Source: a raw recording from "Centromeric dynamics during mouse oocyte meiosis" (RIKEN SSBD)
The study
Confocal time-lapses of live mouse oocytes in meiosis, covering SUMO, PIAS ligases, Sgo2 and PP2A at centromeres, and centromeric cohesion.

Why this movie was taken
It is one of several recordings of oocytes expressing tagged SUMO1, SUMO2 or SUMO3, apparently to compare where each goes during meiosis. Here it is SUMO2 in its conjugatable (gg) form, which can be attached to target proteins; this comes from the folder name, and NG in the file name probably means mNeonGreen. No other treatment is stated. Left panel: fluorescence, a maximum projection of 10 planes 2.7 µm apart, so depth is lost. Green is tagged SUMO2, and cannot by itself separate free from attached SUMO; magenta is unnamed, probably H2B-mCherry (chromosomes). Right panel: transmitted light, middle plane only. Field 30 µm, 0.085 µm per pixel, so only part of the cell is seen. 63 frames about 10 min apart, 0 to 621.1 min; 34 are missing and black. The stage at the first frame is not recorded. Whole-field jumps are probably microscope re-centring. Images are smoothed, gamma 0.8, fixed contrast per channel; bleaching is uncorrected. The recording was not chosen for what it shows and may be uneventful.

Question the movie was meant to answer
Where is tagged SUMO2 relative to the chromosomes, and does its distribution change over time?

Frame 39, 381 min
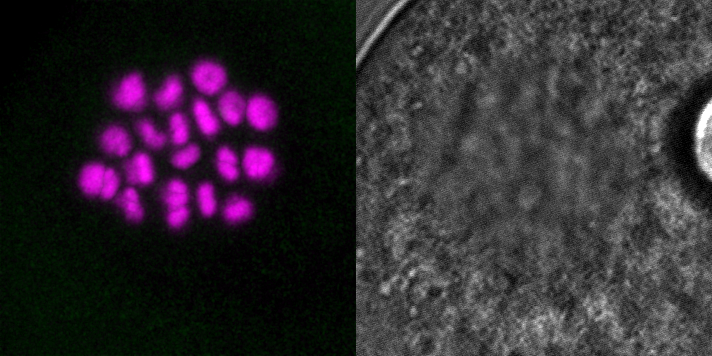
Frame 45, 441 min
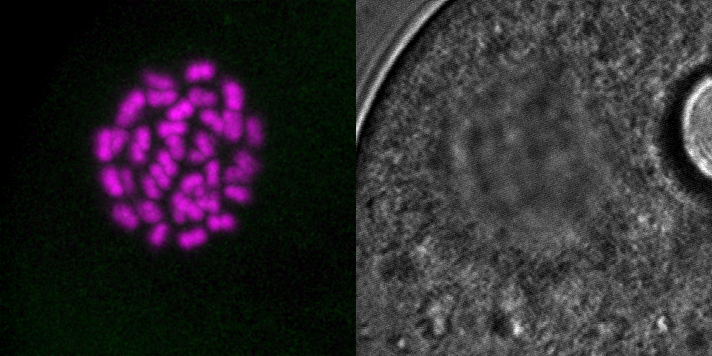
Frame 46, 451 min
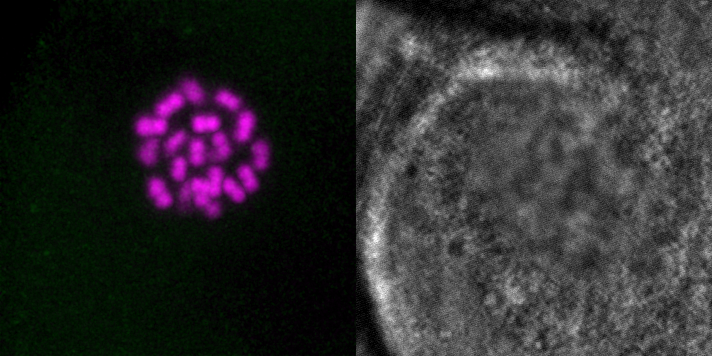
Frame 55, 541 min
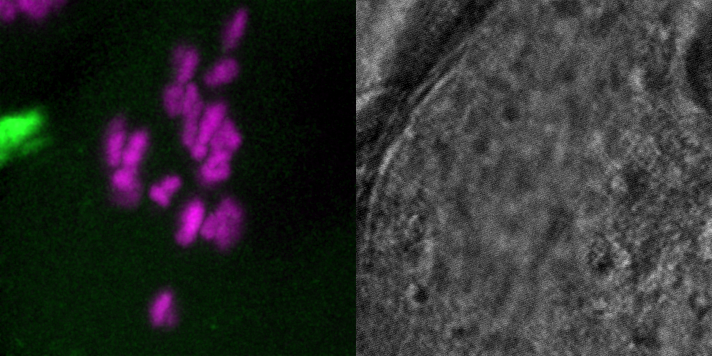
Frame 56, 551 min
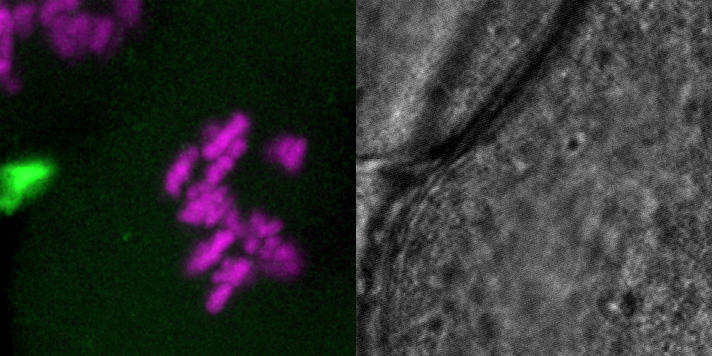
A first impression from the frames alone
SUMO2 returns to chromosomes around anaphase I and is gone by prometaphase II. Frames show: bivalents carried no visible SUMO2 excess from about 70 to 351 min. The signal is faint on them at 381, modest at 441, clear on the segregated set at 451-461 and on the compact mass at 501-511 with some brighter spots, and undetectable at 541. Established: SUMO2/3 has been detected by antibody on anaphase I chromosomes [PMC11496499]. Inference: the faint rise at 381 precedes visible separation, so loading may begin before or at the anaphase trigger instead of following it, and removal coincides with second-division entry. Attachment, non-covalent binding and a larger free pool cannot be separated here.

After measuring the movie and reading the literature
SUMO2 coats chromosomes briefly between the two divisions
In four of four mouse eggs filmed, the small protein tag SUMO2 is almost absent from chromosomes for most of the first division, starts to gather weakly on them shortly before they visibly part, peaks after they part, and is nearly gone in the second division.

Untested first: there is no non-conjugatable SUMO2, centromere marker, anaphase-trigger marker or single-plane data, so attachment, centromeric identity and cause are inferences. The likely source paper could not be opened.

Tagged SUMO2 fills the oocyte nucleus, lingers on early prometaphase chromosomes, then leaves. Through metaphase I, bivalents carry about no more than the gaps between them (-0.41 to +0.29 at 70-351 min). The excess is +2.2 at 451, +4.9 at 501 and +4.0 at 511 min, then +0.18 at 541. The same gain and strong fall occur in 4 of 4 SUMO2 oocytes, all from one date.

The early rise at 381 min needed a harder test, because most green then is a diffuse glow over the spindle zone and a mask-shift comparison gave only about 1.8 SD. After removing a smooth spatial trend and capping bright spots, frame 39 has slope 1.11 [0.77,1.46], against -0.04 to 0.35 in eleven earlier frames. The last frames before separation rise in all four oocytes: 1.11 (main), 1.94 (L14), 0.65 (L8), 0.62 (L12). Bivalents are clearly intact in three; in L12, and in L8's last frame, overlap leaves it open. At 441 min the main oocyte is already in anaphase, with about 40 rods. 'Before visible separation' is supported; 'before the anaphase trigger' is not.

Against a clean disappearance: residual slopes remain at 541-551 min in the main movie (0.73, 0.89) and at the end of L8 (0.86) and L12 (0.76), similar to the early rise in those two oocytes. Rising cytoplasm also masks signal in main and L14, though L8 falls with nearly constant surroundings.

Could processing create this? Bleed-through fails: chromosomes are brightest when the excess is zero. Maximum projection and compaction may enlarge the peak, but compact metaphase II plates show little. Clipping raises dim gaps to zero, so it shrinks differences, but makes ratios unreliable. Missing frames limit timing.

Foci are clear in 2 of 4 (L8, L14). SUMO1 (1 movie) gains weakly; SUMO3 (1 movie) stays on chromosomes through metaphase I, then jumps, so the claim is limited to tagged SUMO2.

The nearest paper opened, PMC11496499, puts SUMO-2/3 on anaphase I chromosomes in fixed mouse oocytes, but also at metaphase I and II. The file label and theme match Ding et al. 2018 on the post-anaphase SUMO pathway, known here through citing papers. The main cycle is therefore almost surely that study's point. What may remain is the weak rise before visible separation, 60% likely; finer time steps, single planes and non-conjugatable SUMO2 would decide it.

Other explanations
(a) Bleed-through: against; chromosomes are brightest (R about 159) when green excess is about zero, dimmer (113-139) when it is largest; <2%. (b) Compaction or overlap of a constant amount, in projection: against; compact metaphase II plates carry little or none and bivalents carry none earlier; <10% as sole cause, may enlarge peak values. (c) Larger free pool in the spindle zone: explains much glow at 381-441, but smooth-trend removal leaves the excess, and in L14 the rise occurs while surroundings fall (tile background 4.98 to 4.1, frames 38 to 43); about 20% for the early rise, <5% for 451-511. (d) Rising cytoplasm hides persistence: contributes in main and L14, where surroundings rise to 11-18; in L8 signal falls 4.95 to 0.4 while surroundings only go 7.3 to 8.7, so loss is real there; about 8%. (e) Non-covalent binding to SUMO-interacting proteins: not excluded by anything here. (f) For the early rise, first unseen separation of homologues: possible for L12 42 and L8 46, not for main 39, L14 41/43 or L8 44 as imaged.

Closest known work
Nearest opened: PMC11496499, antibody to SUMO-2/3 in fixed mouse oocytes: on chromosomes in anaphase I (same), but also at pre-MI, MI and MII (differs: tagged SUMO2 nearly absent at metaphase I and II here; tag, level or sensitivity may explain it). Left as possibly new against it: the live time course, including a weak rise before visible separation. PMC12436617 (passages opened): cites the post-anaphase SUMO pathway; no localisation. PMC9194678 (passages opened): SUMO2/3 with PML around MII chromosomes (differs). PMC8206635 (passages opened): review citing Feitosa 2018, SUMO2/3 at centromeres in MI and MII (differs; SUMO3 movie resembles it). PMC6679583 (abstract only): SUMO in C. elegans oocyte anaphase. Ding et al. 2018: likely the source and closest of all, not opened.

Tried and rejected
Ring contrast mixes spindle-zone glow with chromosome signal; replaced by hull gaps, paired tiles and trend-corrected slope. Mask-shift null is weak because shifted masks overlap chromosomes; it did not separate frame 39 clearly (1.8 SD). Ratios rejected in clipped frames. Slopes are per unit chromosome signal, so they enlarge when chromosomes overlap or dim; sign and CI matter more than size. Dropped from the first draft: 'arms stripped before foci' as part of the novel claim (foci clear in 2 of 4, no marker). The bright green body from about 501 min, probably midbody remnant, was masked. Checks were truncated for later movies; checks cover them. Searches exhausted.

